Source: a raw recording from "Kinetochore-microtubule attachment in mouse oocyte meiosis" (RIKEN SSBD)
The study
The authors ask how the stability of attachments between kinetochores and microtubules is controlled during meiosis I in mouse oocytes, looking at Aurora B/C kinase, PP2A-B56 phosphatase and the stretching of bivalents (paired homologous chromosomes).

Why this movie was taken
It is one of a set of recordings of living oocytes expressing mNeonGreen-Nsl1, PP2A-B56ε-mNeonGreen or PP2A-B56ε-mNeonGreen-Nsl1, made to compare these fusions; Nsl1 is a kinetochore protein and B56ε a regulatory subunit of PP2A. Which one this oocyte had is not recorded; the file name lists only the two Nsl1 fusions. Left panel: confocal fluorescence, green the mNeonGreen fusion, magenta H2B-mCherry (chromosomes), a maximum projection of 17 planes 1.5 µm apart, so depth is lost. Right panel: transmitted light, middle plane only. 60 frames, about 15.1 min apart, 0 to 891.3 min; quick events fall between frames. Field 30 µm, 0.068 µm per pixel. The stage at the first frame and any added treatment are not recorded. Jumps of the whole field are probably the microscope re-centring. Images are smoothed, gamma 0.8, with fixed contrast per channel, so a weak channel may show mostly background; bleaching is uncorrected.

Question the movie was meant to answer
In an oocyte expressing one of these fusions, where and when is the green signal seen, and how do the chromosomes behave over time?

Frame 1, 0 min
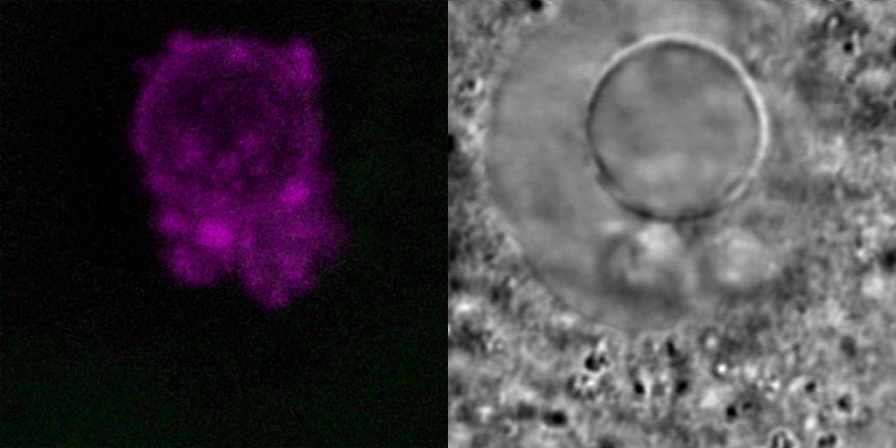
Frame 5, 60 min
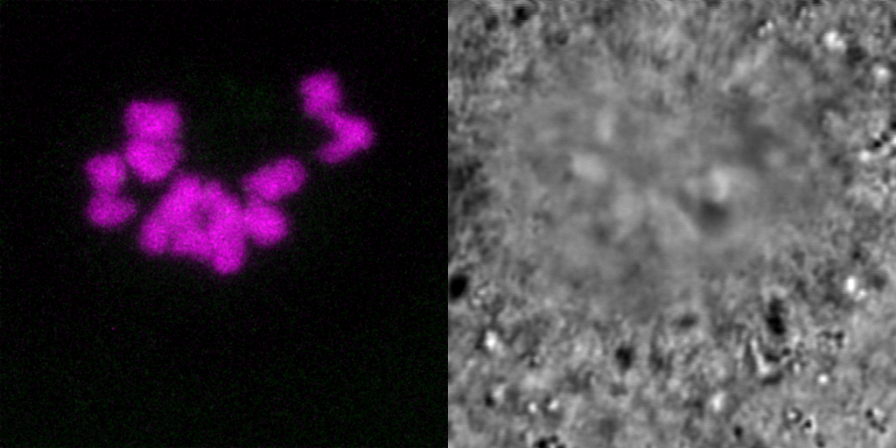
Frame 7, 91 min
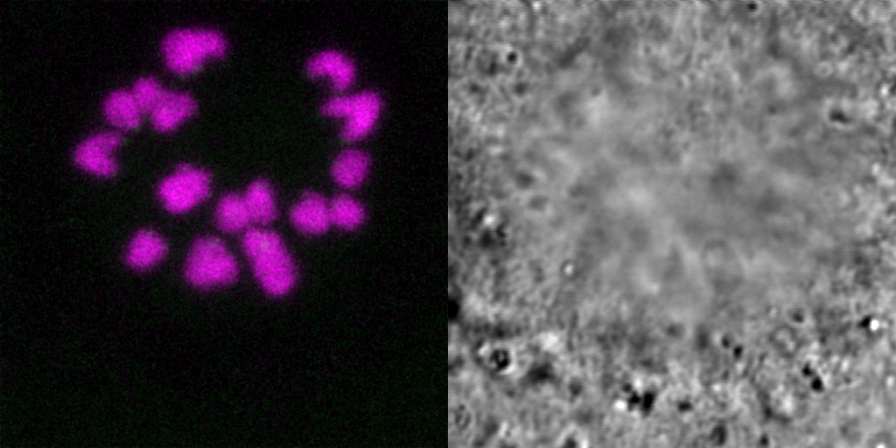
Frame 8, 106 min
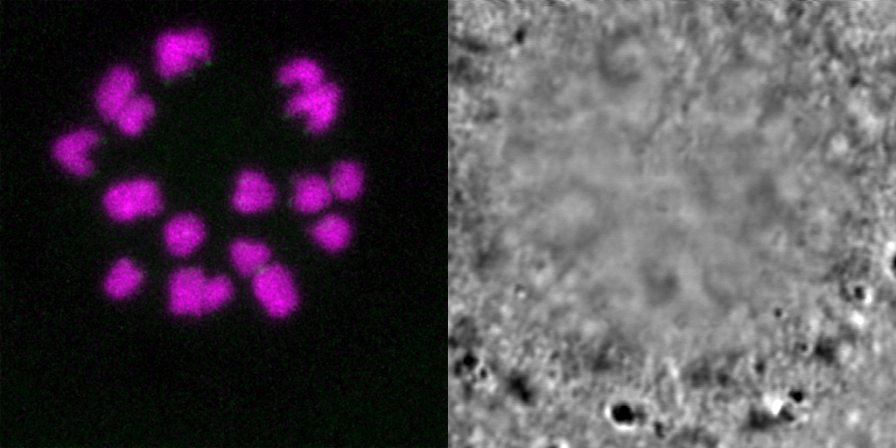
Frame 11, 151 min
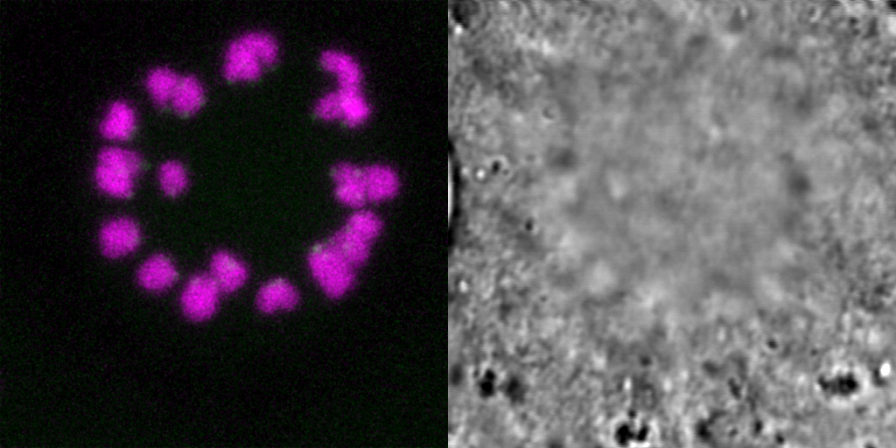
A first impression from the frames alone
The fusion comes and goes at kinetochores, which is unlike a permanently tethered Nsl1 fusion. Seen: no foci lie on chromatin in the intact nucleus; foci build up over 60-166 min, dim by 302 min as bivalents stretch, and are unclear on the clump at 347-378 min while the midzone is bright. Earlier notes record that two sister oocytes already had bright foci in the intact nucleus and no midzone ring. Established: Nsl1 belongs to the structural Mis12 complex, whereas B56 at kinetochores depends on phosphorylated partners and falls with attachment in other cells. Inference: the dynamics look more like untethered B56ε, although the file name lists only the two Nsl1 fusions. If this was B56ε-Nsl1, the B56 half seems to override the kinetochore tether, which matters for experiments that assume constant targeting.

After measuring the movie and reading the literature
Late-loading green kinetochore signal, probably untethered B56
In one of four mouse eggs, the green-tagged protein was almost missing from the chromosomes' attachment sites just after the nucleus opened and built up over about two hours, which fits a free phosphatase subunit better than a tethered one, but which protein this egg carried is not recorded.

The deciding test cannot be run here: no oocyte's construct is recorded, and the source paper could not be read. What follows compares four oocytes by their images alone.

B56 is a regulatory subunit of the phosphatase PP2A; Nsl1 is part of the structural Mis12 complex, so a B56e-Nsl1 fusion should stay at kinetochores. The first reader thought that L14's changing signal looked untethered.

Seen in L14: kinetochore foci are barely above background at 15-45 min, climb to a plateau by 166 min, hold it to 287 min, step down at 302-317 min, and nearly vanish at 332-378 min while a bright ring forms between the separating chromosomes. The step is not a gradual decline during stretching.

Which of this is distinctive? I scaled the three sister movies to L14's signal, noise and clipping. Delayed loading survives: L14 is at 0.14-0.15 of metaphase early on, the sisters at 0.37-0.80 (1 of 4). The pre-anaphase step is also L14's alone (1 of 4), but it spans two frames and depth is unmeasured. The anaphase fall is shared by 4 of 4: L14 reaches 0.12-0.21, L5 0.24-0.38, L3 0.28-0.57, L2 0.33-0.67, so it does not separate tethered from untethered protein. The large midzone ring is in 2 of 4, L14 and L5.

Against the untethered reading: L5 combines a ring with nuclear and early foci; foci brighten through meiosis I in all four, including the Nsl1-like L2 and L3; and foci in L14's intact nucleus at L5's level would be hidden, since clipping removes 66% of pixels and injected foci at 20-40% did not show.

Could processing have made this? The maximum projection, clumping and depth can produce part of the anaphase fall (H2B sharpness drops from 0.078 to 0.061), and black-level clipping part of the nuclear absence. Bleaching would lower later frames and cannot make a slow rise. The matched test argues that processing and weak signal did not make the delayed loading. Nothing here was averaged over oocytes.

Interpretation (inference): L14 carried free B56e, about 65%; a weak or late-incorporating B56e-Nsl1 fusion is the main rival. The record includes free B56e, and its abstract reports progressive B56 recruitment to kinetochores, independent of stretching (PMC7072534). A midzone B56 complex is reported in other cells. What is left as possibly new is the anaphase ring in mouse oocytes, which the unread paper may show. Cause and mechanism are untested. The claim that B56 overrides the Nsl1 tether is not supported by L14.

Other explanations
1. L14 is a weakly expressed B56e-Nsl1 fusion: about 27%. For: L5 shares the ring, and clipping could hide nuclear foci like L5's. Unequal or late expression and slow incorporation of the fusion after breakdown could also delay loading, and is untested. Against: early signal far below L5's after matching (0.14-0.15 versus 0.61-0.80).
2. L14 is mNeonGreen-Nsl1 alone: about 5%. Against: the large ring, absent in L2 and L3; late loading. If L3's small spot is a midbody, it weakens this argument slightly.
3. Anaphase loss is mostly optical: plausible for much of it (about 40% that it dominates). H2B edge sharpness falls from 0.078 to 0.061 as chromosomes clump, and the sisters fall too. It cannot make the midzone ring or the low early signal.
4. Dimming caused by bivalent stretching: not supported. The signal is flat at 166-287 min; L5 foci stay flat while isolated bivalents (n=3-4 per frame) reach aspect 2.1-2.4. Not testable in L14, where 0-6 bivalents per frame were isolated and their length did not change.
5. Midzone as debris or autofluorescence: unlikely; it forms as bundles between separating sets in L14 and, at 5-min steps, in L5.

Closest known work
Nearest: PMC7072534 (opened in passages), a review that summarises the source: BubR1 phosphorylation and PP2A-B56 accumulate at oocyte kinetochores into metaphase I independently of tension. Same: gradual loading. Left over here: the near-loss at anaphase together with a midzone ring in live mouse oocytes, which I did not find in the passages read; the unread source paper may show it.
PMC7108865 (opened in passages): cites Bastos 2014 for a KIF4A-PP2A-B56 complex at the anaphase central spindle; not oocytes.
PMC6398977 (opened in passages): B56 isoforms at centromere versus kinetochore; HeLa cells.
PMC4703885 (opened in passages): Cdk1-dependent B56/PP1 switch on RepoMan; not kinetochore B56.
PMC7363986 (opened in passages): cites the CDK1-BubR1-PP2A model at 4-6 h.
PMC8013787 (opened in passages): live Sgol2, a B56 partner, in mouse oocytes.
PMC10654508 (not opened, abstract only): mouse oocyte midbodies.

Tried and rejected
- Counting foci above 5 SD: clipping makes the noise SD too small.
- Nuclear absence as the decisive sign: rejected after the injection test.
- Deep anaphase loss as a distinctive sign: rejected after the matched comparison; my first draft overstated it, and gave the sisters' early level as 55-70%, where a check gives about 44-68% and a check gives 0.36-0.74 undegraded.
- Raw L2/L3 nuclear values in a check (0.21-0.37) are lowered by the bright-pixel mask; the rescaled values (0.64-0.79) and a check (0.77-0.81) are used.
- Focus intensity against bivalent length in L14: too few isolated bivalents.
- Absolute brightness between oocytes: invalid, contrast is set per movie.
- 'No sister has a midzone ring': wrong, L5 does.

